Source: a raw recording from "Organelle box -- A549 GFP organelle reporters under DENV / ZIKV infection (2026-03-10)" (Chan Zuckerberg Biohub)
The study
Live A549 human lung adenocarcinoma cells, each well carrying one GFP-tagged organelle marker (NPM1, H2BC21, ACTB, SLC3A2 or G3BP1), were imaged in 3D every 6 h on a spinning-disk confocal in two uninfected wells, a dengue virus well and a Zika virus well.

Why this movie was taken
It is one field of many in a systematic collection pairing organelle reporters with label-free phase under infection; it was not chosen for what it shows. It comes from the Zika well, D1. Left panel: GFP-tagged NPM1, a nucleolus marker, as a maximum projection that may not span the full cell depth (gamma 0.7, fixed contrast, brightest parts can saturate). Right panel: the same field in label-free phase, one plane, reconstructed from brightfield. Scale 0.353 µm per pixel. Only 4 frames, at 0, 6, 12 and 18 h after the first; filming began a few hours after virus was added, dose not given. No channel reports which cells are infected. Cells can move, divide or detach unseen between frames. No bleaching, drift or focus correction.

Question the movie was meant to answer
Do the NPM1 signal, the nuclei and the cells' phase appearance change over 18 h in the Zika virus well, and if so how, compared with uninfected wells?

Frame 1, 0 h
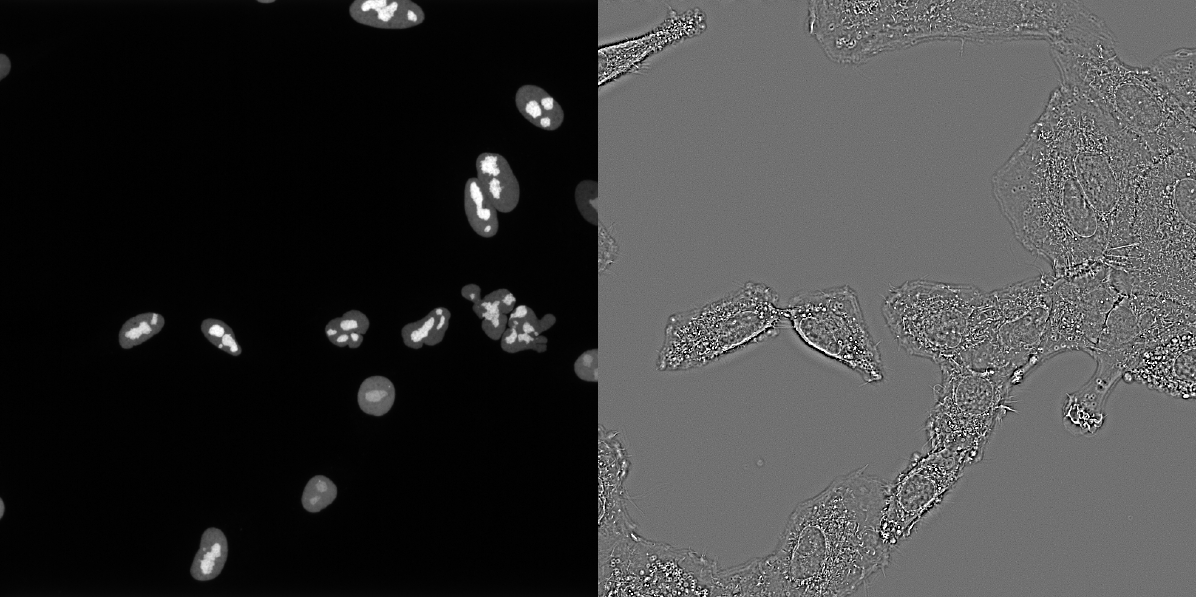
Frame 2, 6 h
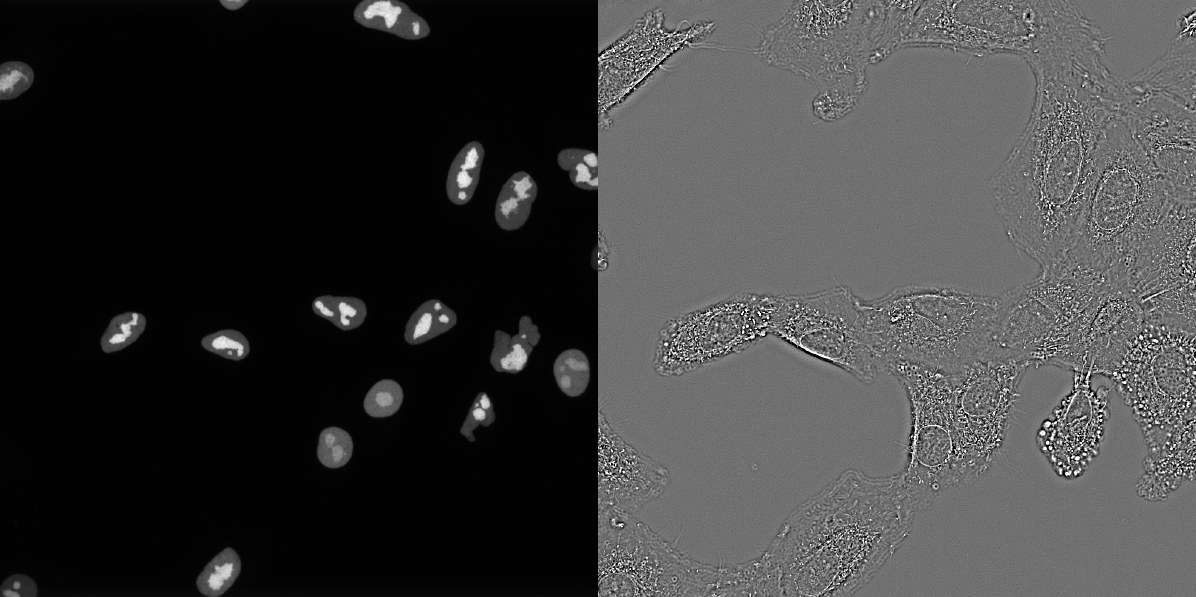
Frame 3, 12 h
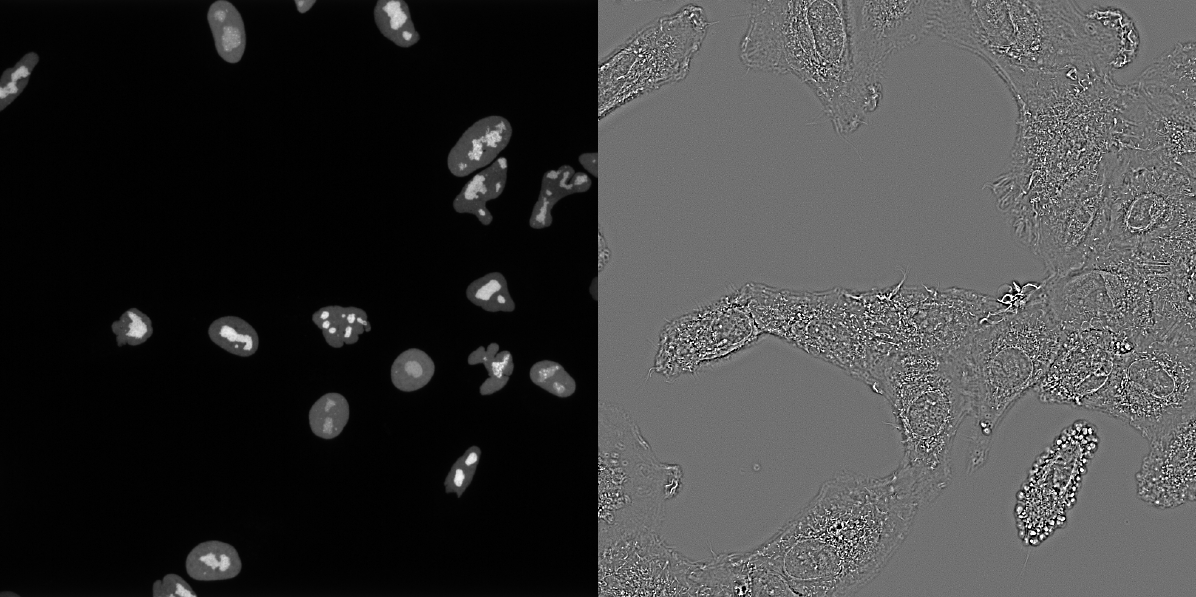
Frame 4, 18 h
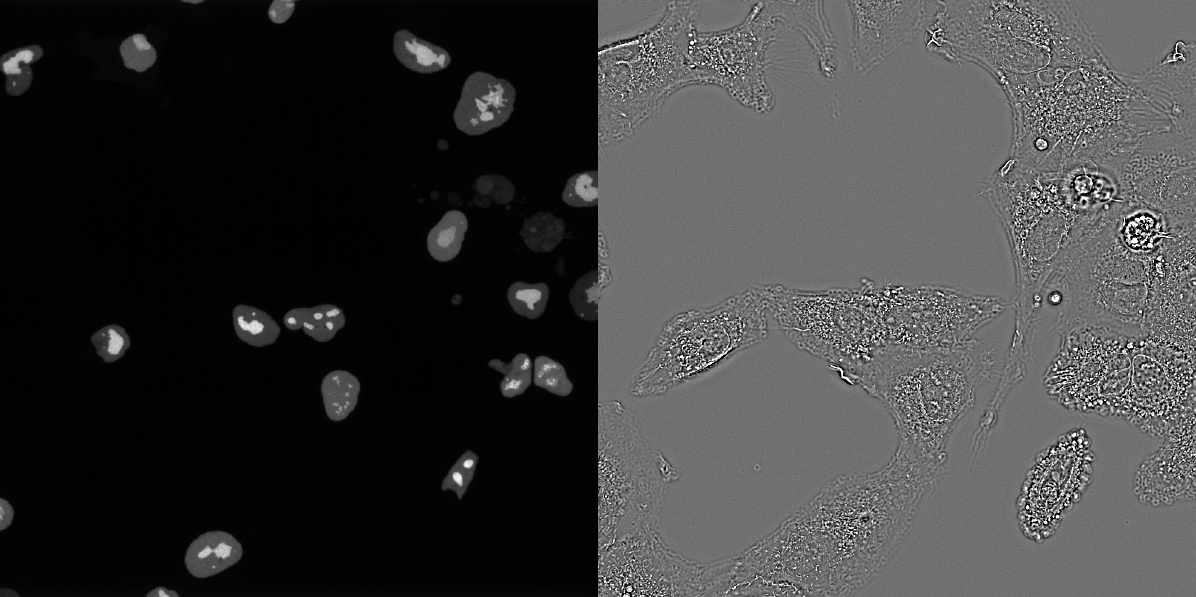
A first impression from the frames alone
Nucleoli of a weak-contrast nucleus break into scattered specks without NPM1 flooding the nucleoplasm. Seen: at 12 h this nucleus has two soft-edged, weakly enriched nucleoli; at 18 h a nucleus in almost the same place holds about a dozen small specks, no brighter nucleoplasm and a smooth intact outline. The other weak-contrast nucleus kept one large nucleolus and moved away, which supports the identity. Known: polymerase I block usually releases NPM1 or rounds nucleoli, polymerase II/CDK inhibition can unravel them into scattered beads, and nucleoli also disassemble in prophase and re-form from small bodies in early G1. Inference: dispersal without release points to lost nucleolar cohesion or mitotic entry more than classical NPM1-release stress. The cell still looks spread in phase, which argues weakly against prophase.

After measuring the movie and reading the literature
One cell's nucleoli scatter, Zika well
In a Zika-exposed well, 1 cell's two nucleoli broke into scattered specks between 12 and 18 hours without NPM1 visibly flooding the nucleus, and 5 other cells with similarly faint nucleoli became speckled by 12 to 18 hours without scattering; whether the virus caused either change is untested.

What could not be tested comes first. No channel shows infection, DNA or mitosis, frames are 6 h apart, and there is one Zika well. Cause and mechanism remain inference.

NPM1 marks the outer, granular part of the nucleolus. A minority of nuclei here has faint nucleoli, mostly 1.5-2.25 times the nucleoplasm. That class is present at 0 h and in uninfected wells, so it is not a sign of infection.

The reported change is real, in 1 nucleus of 1 movie. It has one or two compact nucleoli until 12 h. At 18 h a nucleus 8 µm away, of matching size and signal, holds five clusters with about eleven peaks. Nucleoplasm goes from 0.201 to 0.191, total signal from 307 to 293, and the outline stays smooth. The nucleolar excess that vanished is about 4% of the signal, so only a large release is excluded. The neighbouring faint nucleus stays smooth in the same frames, which are sharp; projection is an unlikely source, though no z-stack was available to check.

Early G1 is unlikely because signal and area did not halve. Prophase is unlikely but open: a prophase-like uninfected nucleus has no bodies left, yet intranuclear phase texture here is as coarse as in that nucleus (41.8 and 41.3).

In other fields nothing scattered: 0 of 5 movies. Faint nuclei in three Zika fields do gain nucleolar specks late: 0/14, 0/13, 4/12 and 4/11 at 0, 6, 12 and 18 h, against 0/30 uninfected and 0/11 dengue nucleus-frames. These hits are six cells, one of them the scattered cell. Two stay clearly speckled for 6 h.

Several measurements speak against a single viral process. The scattered specks are barely brighter than the former nucleoli (2.36 against 2.29), while three speckled cells reach 3.0-3.8. Granular or ragged nucleoli occur in uninfected nuclei just outside the faint class. The cut-offs were chosen afterwards, two hits lie near the uninfected maximum, and 18 h alone is not significant (p = 0.12). Dengue is too thinly sampled to call negative.

I conclude: an interphase loss of nucleolar cohesion in one cell, with a separate, tentative excess of speckled faint nuclei in one Zika well. The record reports nothing. The nearest paper, PMC5709411, shows Zika disrupting NPM1-labelled nucleoli in neural cells mainly by loss of nucleolar NPM1; drugs produce NPM1 globules or concentrated remnants, and TBEV work used NPM1 to argue against rearrangement. What is left as new is small. Blind scoring of all 16 Zika and 32 uninfected fields, then viral-antigen and mitotic staining, would decide it.

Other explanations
1. Mitotic entry (about 12%). For: nucleoli disassemble then; phase texture in the nucleus is raised at 18 h (41.8, against 23.0 in the neighbour and 41.3 in a prophase-like uninfected nucleus). Against: that prophase-like nucleus has 0 nucleolar bodies, maximum 1.27x and cv 0.096; here 5 bodies, 2.36x and cv 0.067. Only one such control, identified by appearance. Decisive test (DNA or phospho-H3 stain, minute-scale imaging) cannot be run.
2. Early G1 (about 4%). Against: signal and area not halved (307 to 293; 180 to 186 µm²); no similar sister beside it.
3. A different cell at 18 h (about 8%). Against: position, size, signal and class match. For: 6 h gaps and the neighbour's required 49 µm move.
4. Stress or well condition not due to virus, or ordinary variation in nucleolar shape (together about 65% as cause). For: one well, few cells, ragged uninfected nuclei just outside the class; faint nucleoplasm declines in this field (0.222 to 0.191) but not in U1_13 (0.253 to 0.261). Against: 0/30 uninfected faint nucleus-frames pass 0.33.
5. CDK9-like nucleolar disassembly: small globules fit, but the drug brightens the nucleoplasm (PMC10723795), not seen here.
6. Artefact of projection, display or focus (<3%). See observation details.

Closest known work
Nearest: PMC5709411 (opened, passages read). Zika-infected neural progenitors and neurons. Same: interphase nucleolar disruption seen with NPM1, smaller nucleolar territory. Differs: infected cells identified by staining, reduced nucleolar NPM1, release to nucleoplasm in neurons, nucleolar number unchanged or lower, fixed neural cells at days; passages read do not describe scattered fragments or bright specks. Dengue capsid acted similarly.
PMC10723795 (opened, passages read): live NPM1-GFP; a CDK inhibitor gives small globules plus brighter nucleoplasm; CX-5461 concentrates NPM1 in remnants. Drugs, no virus.
PMC6785130 (opened, passages read): TBEV lowers rRNA synthesis; NPM1 used to verify that nucleoli were not rearranged in DAOY cells.
PMC12548426 (abstract only): Oropouche virus redistributes NPM1.
Left as new: the 1 scattering nucleus without bulk release, and late specks in 6 faint nuclei of one Zika well, both without proof of infection.

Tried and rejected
Counting nucleolar bodies did not separate conditions: uninfected nuclei also have 4-7. A wide-scale contrast score and lower peak-count cut-offs flagged ordinary uninfected nuclei, nuclear edges and the dim, blurred dengue 6 h frame. With >=0.20 peaks, uninfected U1_13 (244,492) at 6 h has 14, more than the scattered nucleus's 9. I then used the mean of the three sharpest peaks. Its 0.33 cut-off, and the faint-class limit of ratio 2.35 (in the trough of the ratio histogram), were chosen after seeing data. Uninfected maximum is 0.30, close to the two weakest Zika hits (0.34, 0.37); at 0.30 dengue gives one hit; at 0.50 four Zika cells remain, 0 uninfected. Fisher, late frames 8/23 against 0/17, p = 0.013; 18 h alone 4/11 against 0/7, p = 0.12, not significant; cells recur, so descriptive only. Z13 (227,30) at 12 h (0.34) has no certain 18 h match; a nearby faint nucleus is at 0.21. Irregular nuclei were excluded, including Z12 (520,290), speckled by eye. High-contrast nuclei were not compared.

